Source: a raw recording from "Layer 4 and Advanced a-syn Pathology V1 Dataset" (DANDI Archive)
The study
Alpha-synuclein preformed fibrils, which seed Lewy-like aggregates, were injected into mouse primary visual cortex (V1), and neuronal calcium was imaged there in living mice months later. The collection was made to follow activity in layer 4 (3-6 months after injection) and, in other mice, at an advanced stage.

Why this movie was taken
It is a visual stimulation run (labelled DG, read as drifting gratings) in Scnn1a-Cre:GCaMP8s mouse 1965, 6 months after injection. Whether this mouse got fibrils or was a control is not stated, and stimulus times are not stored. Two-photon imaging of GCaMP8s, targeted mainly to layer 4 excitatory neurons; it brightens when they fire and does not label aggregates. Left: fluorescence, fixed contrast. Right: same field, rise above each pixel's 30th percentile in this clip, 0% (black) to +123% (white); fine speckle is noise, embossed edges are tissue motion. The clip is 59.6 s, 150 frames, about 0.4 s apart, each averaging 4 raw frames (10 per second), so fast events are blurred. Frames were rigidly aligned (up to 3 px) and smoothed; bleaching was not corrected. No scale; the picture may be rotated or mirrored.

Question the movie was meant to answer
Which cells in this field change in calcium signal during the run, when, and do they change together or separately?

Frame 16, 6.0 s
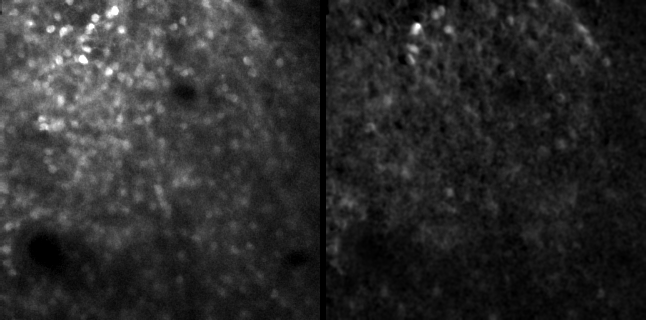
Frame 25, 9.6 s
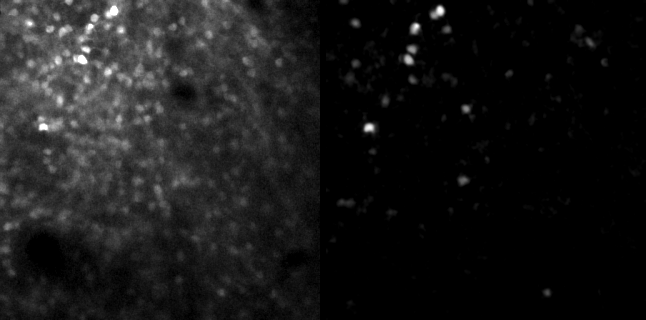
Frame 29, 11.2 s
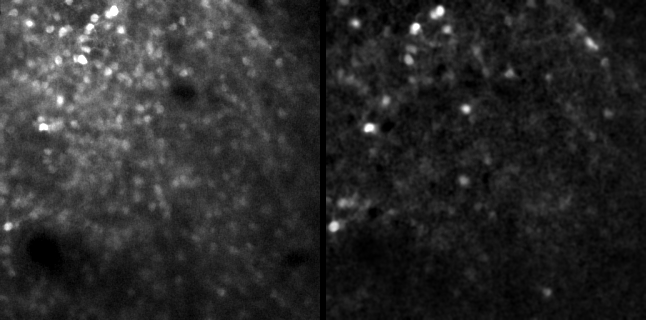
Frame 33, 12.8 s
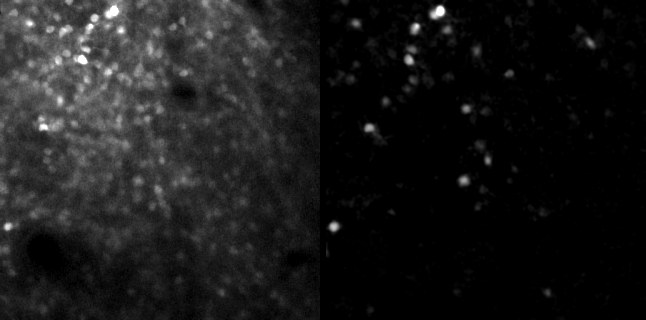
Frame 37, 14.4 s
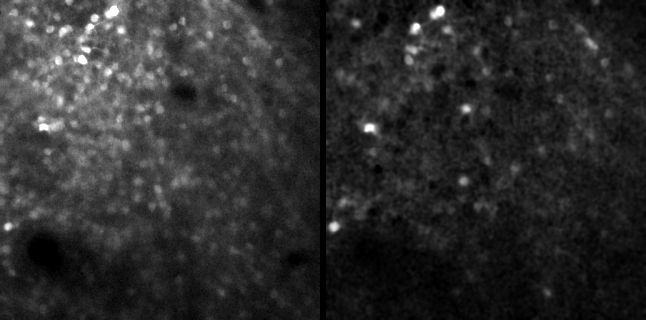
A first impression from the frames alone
A widely scattered group of neurons is held active for about 15 s and is released nearly together at about 20-22 s. Frames: cells far apart, in both dense and dim tissue, are up by 6-10 s. They survive several collapses of the diffuse signal (9.6, 12.8-13.6, 17.2-18.4 s). Most then drop between 20.4 and 22.0 s, and most stay low afterwards; the upper dense-region cells last slightly longer. The group shares its ending more clearly than its onset, and it outlasts several 4 s cycles, so a single brief grating does not obviously explain it. Knowledge: GCaMP8s decays in well under seconds, so a hold this long suggests continued firing or poor calcium clearance. Inference: a shared behavioural or network state (arousal, running, recurrent activity) ended, or an axial tissue shift at the 20.8-21.2 s movement took these cells out of best focus. Activity moves from the dense region toward mid-field and the large vessel afterwards, which fits either reading.

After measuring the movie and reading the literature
Scattered visual neurons brighten and dim nearly together
Twenty-four scattered nerve cells in mouse visual cortex were bright for up to about 16 seconds; about half of them brightened within one three-second window and about half dimmed within another, and neither a focus shift nor a proven disease effect accounts for it.

Tests that could not be run come first. Whether this event follows the gratings needs stimulus times; whether it follows arousal, running or gaze needs behaviour; a focus shift needs a z-stack. None is stored.

The first reader saw a scattered group held bright for about 15 s and released at 20-22 s. The group is real: 24 cells, chosen only for being bright at 10-16 s, lie far apart. Twelve of 24 fall most steeply in one 3 s window near 22-23 s (p=0.03), and 13 of 24 rise most steeply near 6-8 s (p=0.019). These margins are one cell above the 95th percentile, and about half of the group switches at other times. The start is thus as shared as the end. Dividing each cell by the field leaves 12 of 24 at each edge, not retested against a null.

I first thought the hold was four separate responses, because traces dip about every 4 s. That is not established. The whole field dims by nearly the same fraction, in members and in 271 other somata alike. Subtracting neuropil does not remove this. After field division 16 of 24 cells keep three dips, no more than shuffled traces allow (p=0.13), though a weak phase agreement remains. Continuous firing is therefore not excluded. Poor calcium clearance of the whole group is unlikely, since six of seven measured cells halve within 1.6 s of their last peak. The flattest plateaus are partly clipped by the display.

A focus shift should dim some cells while brightening others. Of 331 cells picked on the median image, 12 were brighter in the block than before and after and none dimmer, though a looser threshold gives 24 and 8. Still structures match slightly less well across epochs, so a small deformation is possible.

Processing: four-frame averaging and smoothing blur timing by about half a second; the 60 s excerpt hides earlier and later cycles; the 30th-percentile baseline and contrast ceiling shape the right panel and the plateaus. My traces come from the left panel. None of this should create far-apart cells with shared edges.

Tuned responses under repeated or neighbouring stimuli are my favoured cause (45%), state or gaze next (35%). The group was not matched as cleanly in 0 of 5 other movies, while looser switches occur in all five. The nearest opened paper, PMC8376248, already reports transient V1 ensembles; what is left is one layer 4 example. The mouse's injection is unknown, so nothing follows about fibrils.

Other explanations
1. Behavioural or network state (running, arousal, gaze) selecting the cells: about 35%. For: partly shared start and end over far-apart cells; longer than one 4 s cycle. Against: no general brightening in the block (field mean 180 before, 174 during, 163 after). Test not possible: no running or pupil record.

2. Continuous firing or slow calcium in the group: continuous firing is now NOT excluded, because the beats that spoke against it are mostly field-wide dimming. It is compatible with explanations 1 and 2 above. Poor clearance for the whole group: about 5%; in seven measured cells the last peak halves in 1.2 s in five, 1.6 s in one and 4.0 s in one, measured without field division. Heavily clipped upper cells fade over about 22-26 s and could be slower.

3. Axial shift: about 5%. Of 331 ROIs picked on the median image, 12 were at least 0.15 brighter (20th percentile) in the block than both before and after, and 0 dimmer; with the median, 10 and 0. At the looser 0.08 threshold the median gives 24 brighter and 8 dimmer. Sharpness does not step. Against my view: low-activity pixels correlate 0.992 across epochs against 0.995-0.996 within, like a 0.5-1 px shift, so a small deformation is possible. No z-stack or real axial shift as positive control.

4. Field dimming, bleaching or clipping creating the group: about 5%. Field division keeps the joint edges (12 and 12 of 24); 18 of 24 are under 5% clipped.

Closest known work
Nearest: PMC8376248 (passages opened), V1 layer 2/3 ensembles in awake mice during spontaneous activity and repeated single-direction 2 s gratings. Same: coactive cell groups, some transient. Differs: layer, random gaps, stability over weeks. Left as new: only one instance, in layer 4, of a group up for about 16 s with partly shared edges.
PMC10060165 (passages opened): GCaMP8 in V1, 2 s blank plus 2 s grating, randomised directions; layer 2/3, light anaesthesia; no multi-trial block in the passages read.
PMC7092962 (passages opened): about 90% of layer 4 cells answer gratings, with broad tuning; no joint release in the passages read.
PMC8643497 (passages opened): striatal fibrils, S1 layer 2/3: more activity, higher correlation during whisking, unchanged kinetics; other area, and injection unknown here.
PMC6971207 (passages opened): Scnn1a layer 4 responses fall within familiar grating blocks; phase-reversing stimulus.

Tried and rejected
Four cell-specific beats: apparent after neuropil subtraction, mostly lost after dividing by the field. Also, 4.5 s carried slightly more variance than 4 s in the uncorrected block (0.41 and 0.38). A 16 s or 8 s stimulus block as a rule: an 8 s window suggested 16 s, other tests did not. Matching the field to the same mouse's other runs gave weak peaks (0.27, 0.09), so cells were not tracked. One vessel check failed because that lumen lies at the display floor.

